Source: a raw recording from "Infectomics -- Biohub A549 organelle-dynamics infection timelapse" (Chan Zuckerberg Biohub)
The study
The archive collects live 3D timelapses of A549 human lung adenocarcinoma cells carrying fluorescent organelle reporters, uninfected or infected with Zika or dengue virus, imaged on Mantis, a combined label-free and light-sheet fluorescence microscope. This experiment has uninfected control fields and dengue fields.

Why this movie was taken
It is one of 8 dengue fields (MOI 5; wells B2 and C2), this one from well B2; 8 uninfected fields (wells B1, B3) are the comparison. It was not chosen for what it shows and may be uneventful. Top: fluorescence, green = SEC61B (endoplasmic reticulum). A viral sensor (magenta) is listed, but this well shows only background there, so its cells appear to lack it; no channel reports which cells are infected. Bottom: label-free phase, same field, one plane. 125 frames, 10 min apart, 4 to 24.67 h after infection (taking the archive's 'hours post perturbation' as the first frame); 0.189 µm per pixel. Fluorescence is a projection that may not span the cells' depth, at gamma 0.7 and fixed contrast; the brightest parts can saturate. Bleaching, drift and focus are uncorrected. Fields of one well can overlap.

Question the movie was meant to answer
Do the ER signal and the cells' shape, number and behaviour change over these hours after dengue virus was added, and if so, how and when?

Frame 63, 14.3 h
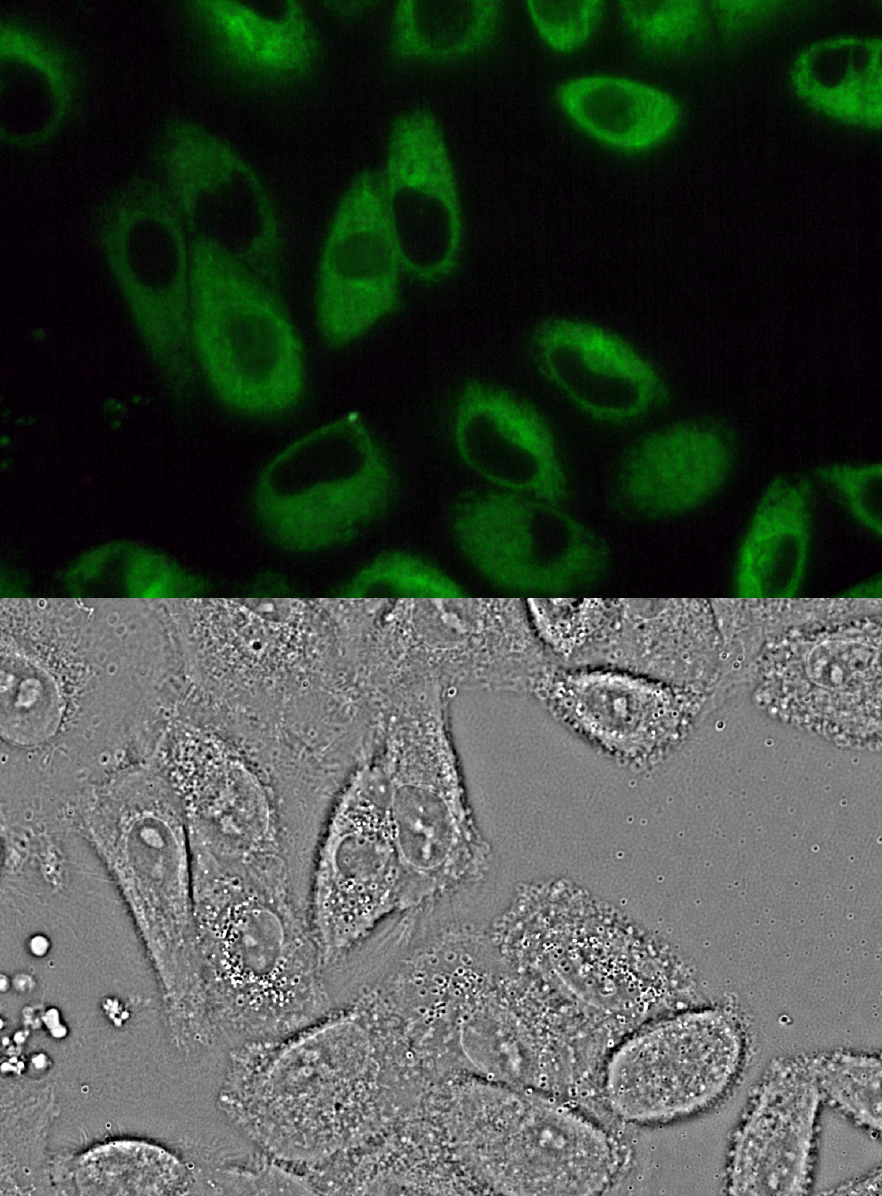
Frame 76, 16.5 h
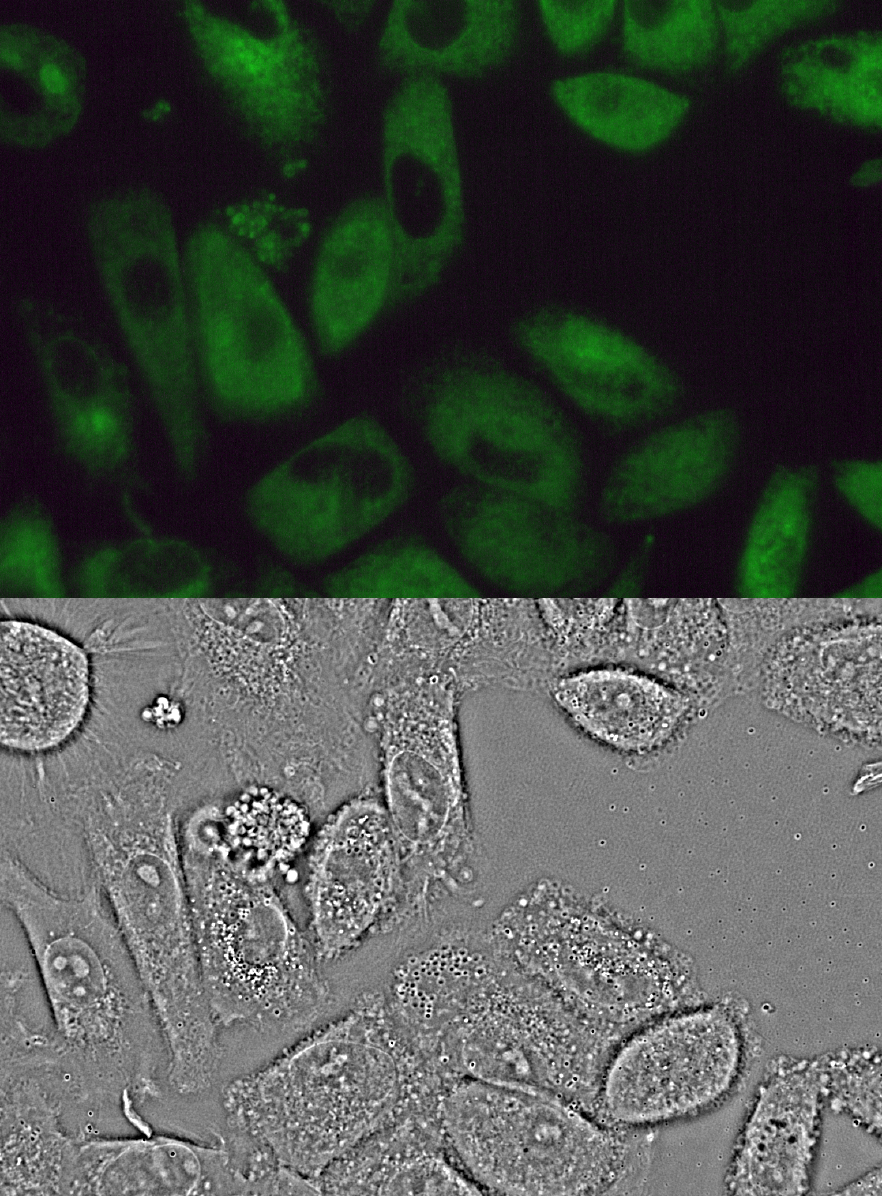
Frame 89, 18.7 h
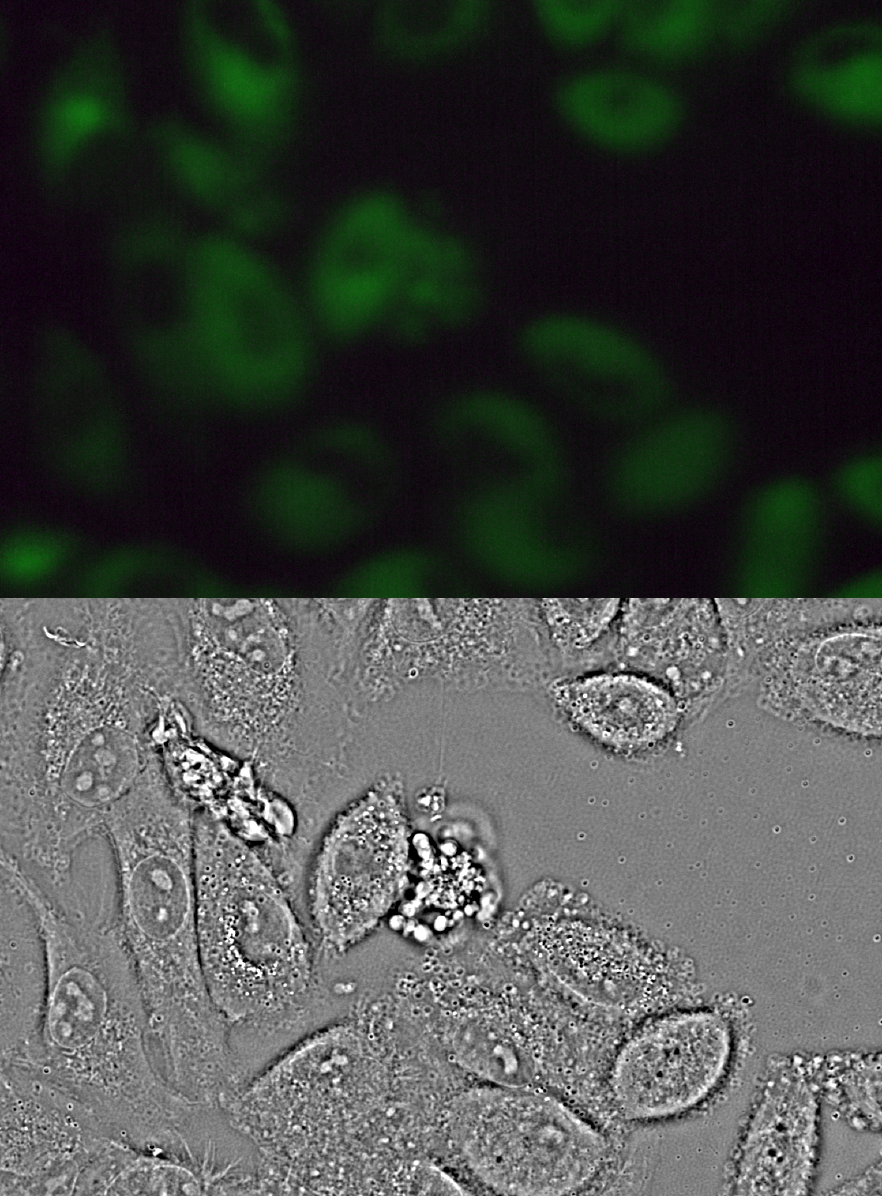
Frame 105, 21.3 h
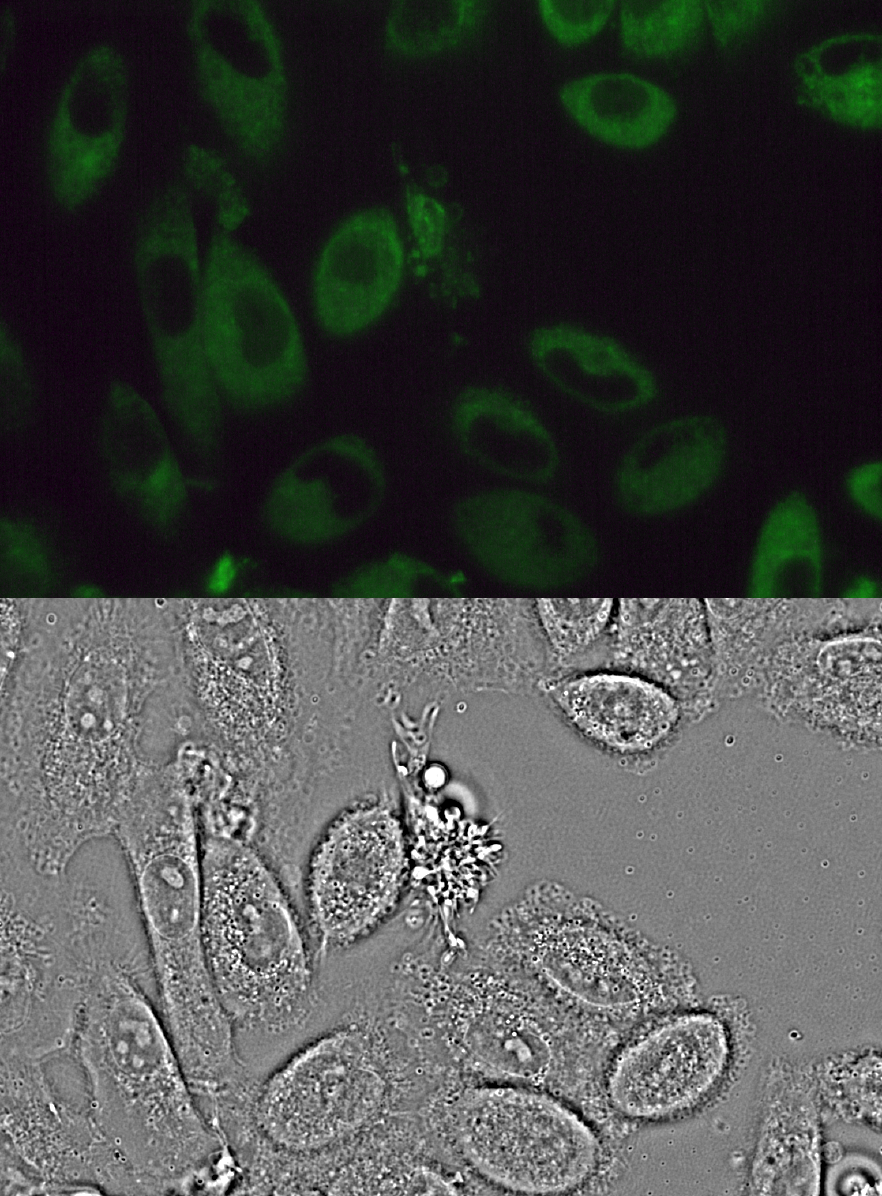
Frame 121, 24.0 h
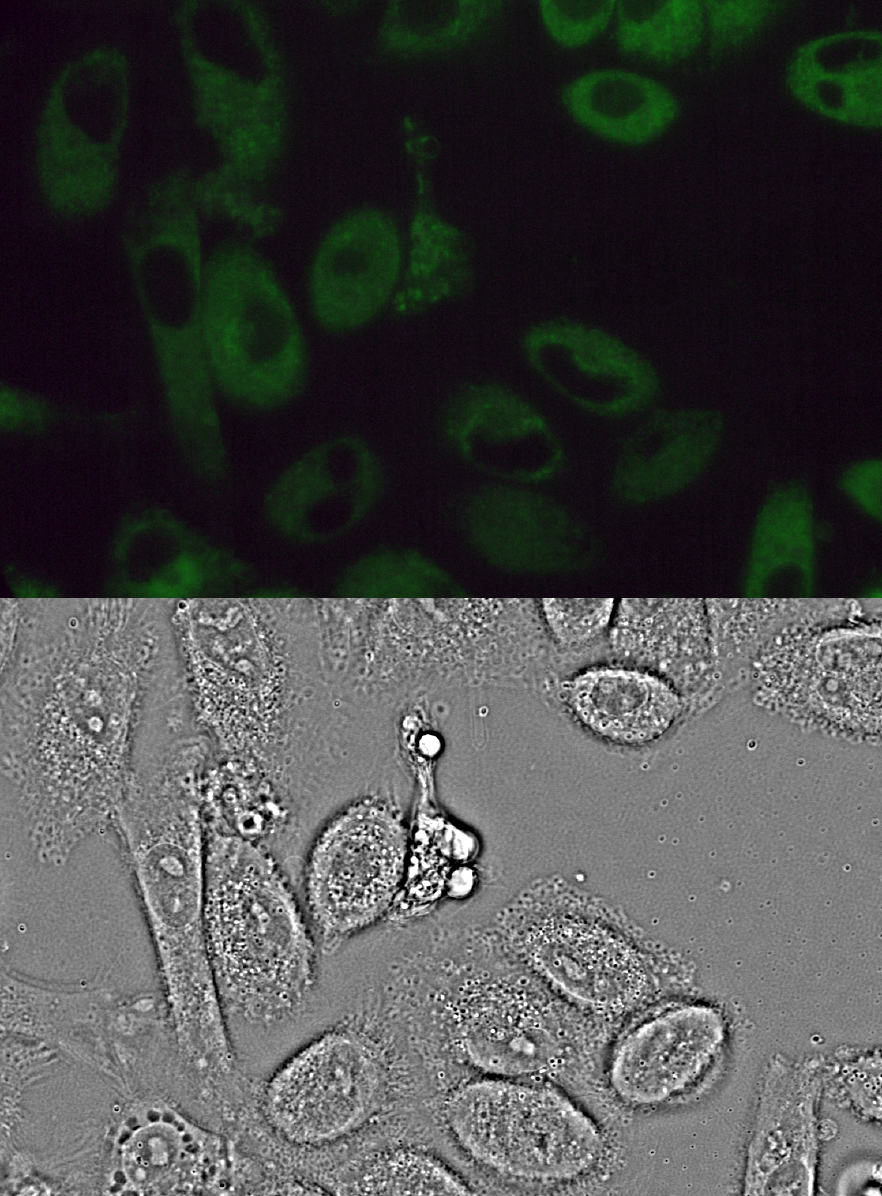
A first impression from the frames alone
Run of separate cell deaths beginning at 13.7 h, about 1.5-2 h apart for the first four. A lower-left cell recoils out of view at 13.7 h (probable death), then cells bleb at 15.7, 17.8, 19.2 and 24.2 h. None shows an obvious ER collapse beforehand; spread cells with sharp nuclear voids become blebbed masses within ten minutes. Two of the dying cells had narrowed or elongated in the preceding hours. Inference: this could be asynchronous virus-induced apoptosis, or death could be favoured by loss of neighbours and attachment. The earlier notes report fewer and later deaths in three uninfected fields, but counts are small.

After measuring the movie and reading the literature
Scattered cell deaths after dengue, from about 14 hours
In one dengue-exposed field of lung cells, four cells were seen to burst into blebs one at a time between 15.7 and 24.2 hours and a fifth probably died just out of view at 13.7 hours; similar deaths occur in four of four dengue fields but also in one of two uninfected fields, so the virus is a likely but unproven cause.

What cannot be tested comes first: no channel shows which cells are infected, there is no caspase marker, controls received neither virus nor vehicle, and I scored 6 of 16 fields without per-cell rates. The cause therefore stays open.

What is seen: four cells burst into blebs in the main movie, at 15.7, 17.8, 19.2 (bottom edge) and 24.2 h, each within one 10-minute interval. The fifth, at 13.7 h, is inferred: a large pale cell at lower left withdraws between frames 58 and 59, and blebbed fragments enter at the same edge 20-30 minutes later. A rounded, probably dead body at lower right from about 19.3 h was missed. Phase and ER agree and no frames repeat, so the projection or bleaching did not make these deaths.

Two details need trimming. The spacing is not notably regular: random timing does as well 24% of the time, and the evenness of the first three gaps was picked afterwards. There is no abrupt ER collapse, but the cells dying at 17.8 and 24.2 h dimmed by 44% and 50% in the hours before, slightly more than every survivor measured. These values come from hand-placed circles on a projection. The oval cell lacked a sharp nuclear void until about 21 h.

Late deaths occur in 4 of 4 dengue fields (in-field counts 4, 4, 2 and, coarsely, at least 9) and in 1 of 2 uninfected fields (2 and 0). For B2 against B1 the in-field excess, 10 in 3 fields against 2 in 2, gives p = 0.08; with edge events, 13 against 2, p = 0.03. Both treat fields sharing a well as independent. One dengue field already had a blebbed body at 4.3 h. I infer dengue-raised apoptosis at about 60%, with background or imaging stress plus well differences at about 35%.

Spread of death between neighbours is weakly supported: one touching pair in B2_000001 died 1.5 h apart, but 3 of 3 cells pressed against corpses in the main movie were alive 7-9 h later.

No paper accompanies the archive. Dengue-associated death of A549 cells is documented, with 16.2% sub-G1 cells at MOI 5 after 48 h. Seeing single deaths before 25 h is compatible with that, and little is new. Scoring all 16 fields per cell, with viral antigen, caspase and a vehicle control, would settle it.

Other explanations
(a) Background, phototoxic or culture-stress death, the excess being due to well, handling or density (about 35%). For: same form and lateness in B1_001000; controls received no virus or vehicle; in-field p = 0.08. Against: late deaths in 4 of 4 dengue fields from two wells.
(b) Neighbour's death or lost attachment as main trigger (about 5%). For: one touching pair in B2_000001 died at 19.0 and 20.5 h; the 15.7 and 17.8 h cells were in the same cluster, and both narrowed first. Against: in the main movie 3 of 3 cells seen pressed against the corpses of 15.7 and 17.8 h are alive at 24.7 h; the oval cell died away from any corpse; one narrow cell beside the first corpse also survived. No formal neighbour test was run.
(c) Regular spacing: not supported over all gaps (p = 0.24).
(d) Imaging artefact: unlikely; phase and ER agree over many frames. Projection, gamma and bleaching could alter the ER percentages but not create blebbing in the separate phase plane. A single plane and a small field can miss deaths or show corpses that drifted in, in every movie.

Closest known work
Nearest: PMC3817122 (opened, passages): dengue-infected A549 after 48 h, sub-G1 death 4.1% at MOI 0.5 and 16.2% at MOI 5 without IFIT3 knockdown. Same cell line and MOI; differs in being a population endpoint at 48 h. What is left as new is only the live timing and form of individual deaths before 25 h, without proof of infection.
PMC2045667 (opened, passages): dengue in A549 at MOI 10 activates the unfolded protein response within about 24-48 h and discusses ER-stress apoptosis; no live imaging of death in the passages read.
PMC9640912 (opened, passages): live ER imaging during dengue infection, perinuclear ER signal rises over about 20 h in infected cells; death is not described in the passages read, and here the uncorrected ER signal falls.
PMC8024479 (not opened; abstract): review of flavivirus apoptosis.

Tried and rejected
Automatic death counting from phase contrast: responds also to debris and texture, kept only as weak support. Field overlap by edge matching at frame 60: no convincing match among three B2 or two B1 fields; moderate matches (0.2-0.45) between right-edge strips at one position suggest a fixed pattern, but overlap outside frame 60 was not tested. Closer inspection of C2_001000 and B1_000001 and cell counts failed at the picture limit, so those two fields rest on the 40-min sheets. Threshold-based cell area was too texture-dependent to serve as denominator. A check was a script error, rerun as a check. Not examined: the other B2 field, C2_001001 and other C2 fields, two B1 fields, well B3.

